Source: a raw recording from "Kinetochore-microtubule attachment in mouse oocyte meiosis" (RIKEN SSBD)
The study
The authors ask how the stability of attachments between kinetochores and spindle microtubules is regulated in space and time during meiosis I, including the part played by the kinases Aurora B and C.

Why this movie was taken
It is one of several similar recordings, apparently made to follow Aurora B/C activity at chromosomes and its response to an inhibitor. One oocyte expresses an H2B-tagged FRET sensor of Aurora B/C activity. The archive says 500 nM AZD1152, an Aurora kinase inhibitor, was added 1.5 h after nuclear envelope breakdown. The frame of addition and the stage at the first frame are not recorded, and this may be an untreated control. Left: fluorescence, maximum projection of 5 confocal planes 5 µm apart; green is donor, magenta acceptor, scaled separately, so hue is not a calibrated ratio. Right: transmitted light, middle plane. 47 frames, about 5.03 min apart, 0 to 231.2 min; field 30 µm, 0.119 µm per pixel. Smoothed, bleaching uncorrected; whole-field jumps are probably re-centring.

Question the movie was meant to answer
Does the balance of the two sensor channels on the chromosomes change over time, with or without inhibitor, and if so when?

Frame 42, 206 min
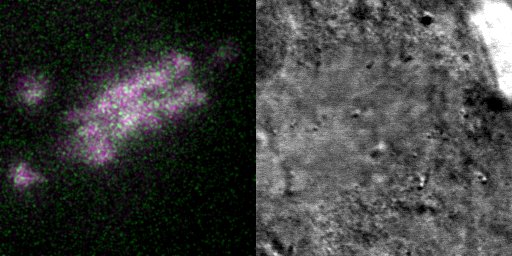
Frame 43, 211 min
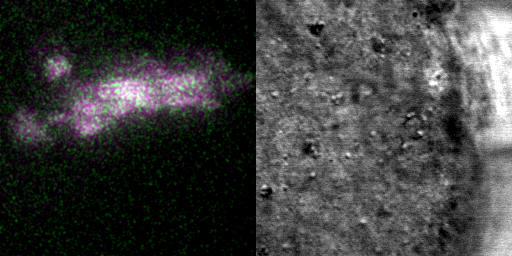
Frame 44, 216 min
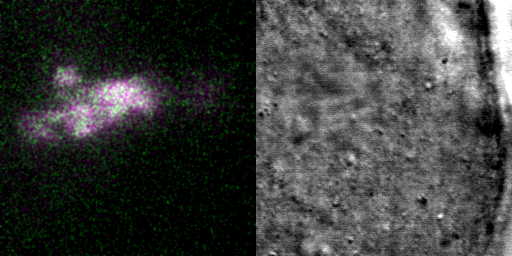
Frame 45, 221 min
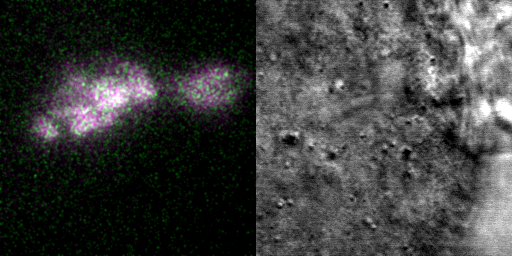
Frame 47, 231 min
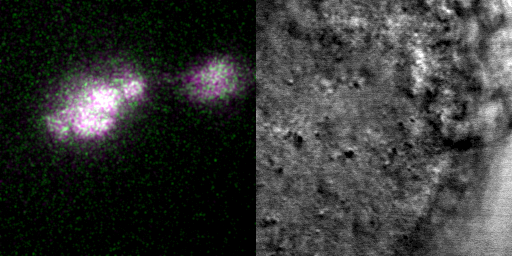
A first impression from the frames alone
Chromatin divides along the band's long axis, with its tip already at the cortex. Seen: the band points at the margin and its tip reaches it by 211 min. By 221 min it is constricted into two masses along that same axis. Known: in an ordinary meiosis I, homologues leave a plate at right angles to its length, and a half-spindle lies between plate and cortex. Inference: either bivalents were spread along the spindle as far as its cortical pole, or anaphase stretching had already begun by 206-211 min and the band was segregating chromatin with incompletely separated arms. A third reading is that cortical contraction pinched a misplaced chromatin mass. These make different predictions and the unlabelled spindle leaves all three open.

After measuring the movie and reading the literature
Badly aligned egg chromosomes split very unequally
In this one mouse egg, a badly aligned band of chromosomes came to point at the cell edge, and a small part of it, about one fifth, was cut off at the surface, an uneven division whose cause the movie cannot show.

In normal meiosis I about half the chromatin goes to the polar body (established knowledge). In this one oocyte, a minority does.

First, what failed or could not be tested. My first measurement suggested that the chromatin band stretched before it split. A stray chromosome had merged into the frame 43 mask; once strays are removed the length is nearly unchanged, 13.3-14.5 µm before and 13.3-15.6 µm after depending on threshold, and the narrowing is also threshold-dependent. I withdraw stretching for this movie. Kinetochores, spindle and cortex are unlabelled, and treatment is unrecorded, so mechanism and cause are untested.

What is seen: chromosomes remain scattered around a loose band, with two strays at 206-211 min. The band comes to point at the margin. About 40 of its 58 degrees of turning is shared by the strays, so the re-pointing is mainly rotation (hand calculation). By 221 min two masses lie along that direction, joined by a thinning bridge. The outer mass holds 11-21% of the signal over both channels and all thresholds tried, and 23% of the area.

Could the image processing have made this? Projection can hide tilt, and planes 5 µm apart can dim a mass: the outer one is about half as bright as the inner, so its share may be underestimated, and total signal drifts too much to prove complete sampling. If brightness were equalised the area share is still only 23%, but depth is unknown. Frame 44 is a focus change. The two masses themselves persist in three later frames and are not an artefact.

Other movies: L19 draws out along its division axis and forms a waist with 38-43% outside, then shortens unseparated. L25 bulges at about 166-176 min and ends with one mass without signal halving. L2 does not divide. So a waist along the band recurs in 1 of 3, the strong inequality in 0 of 3, and 3 of 3 oocytes that attempted division look abnormal.

Published work on loss of Aurora B and C activity describes misalignment and polar bodies that start and retract, like oocytes in ZM447439 or AZD1152 (PMC3937256; review PMC4534787). That makes inhibition a plausible cause, but the channel ratio marks no drug step. I favour abnormal meiotic exit with a minority of chromatin cut off (75%), undecided between unresolved or whole bivalents caught unevenly (40%) and stretched unresolved arms (35%). A tilted normal plate remains possible (12%).

What is left as new is one measured share in one oocyte. The source paper's full text was not reachable. Interest is low.

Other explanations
A. Tilted ordinary plate with homologues separating at right angles to it, about 12%. FOR: frames 36-41 look like a loose plate; a maximum projection of 5 planes can hide tilt; rotation out of plane could make the narrowing. AGAINST: 11-21% of signal and 23% of area outside rather than half. It is not excluded, because the outer mass is about half as bright as the inner and may be partly out of focus.

B. Cortical contraction pinching a misplaced mass with no anaphase forces, about 8%. FOR: unequal cut inside a bulge, and no proven stretching in this movie. AGAINST: L19's waist forms while its array is lengthening, though that is another oocyte.

C. Projection, focus or re-centring artefact, about 5%. FOR: frame 44 is a focus change, and the field moves between frames. AGAINST: two masses and a thinning bridge in three later frames with a stable share.

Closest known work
PMC3937256 (opened, targeted passages) is the nearest opened. It says a dominant-negative that disrupts Aurora B and C gives misaligned chromosomes, and polar bodies that begin and then retract, reminiscent of ZM447439 or AZD1152. Same: misalignment and abnormal polar-body formation. Differs: the passages read do not give an unequal chromatin share or division along a band, and this oocyte shows no retraction by 231 min. Left as new: only the measured share in one oocyte.
PMC4534787 (opened, targeted passages): review listing misalignment, premature segregation and cytokinesis failure.
PMC7363986 (opened, targeted passages): cites the source study; no such division in the passages read.
PMC5827026 (abstract only): Aurora B promotes cohesin release in C. elegans oocytes; other species.
PMC2994640 (abstract only): other kinases and Rec8 cleavage; background.
Recalled lead, not found in a check: Aurora B/C-dependent phosphorylation promoting Rec8 cleavage in mammalian oocytes.

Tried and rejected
- Stretching of the band before the split: withdrawn after strays were removed from the mask (a check against).
- Narrowing: depends on threshold.
- Re-pointing as a plate turning into an axial band: mostly rotation, with 17-19 degrees unexplained (hand calculation).
- Bivalent direction from texture: 13-39 degrees from the band axis in frames 37-41, but coherence only 0.14-0.29.
- Dating the drug by channel ratio: no clear step.
- Conserved total signal as proof of full sampling: weak. Totals drift upward (821-876 in frames 40-42, 997 in frame 43, 943-956 in frames 45-47).
- Automatic waist search in L19 frame 42: gave 2-7%, a cut near the array's end; not used.
- Clipping: saturated pixels rise 134 > 474. Inferred to be mainly in the brighter inner mass, so it would hide inequality.

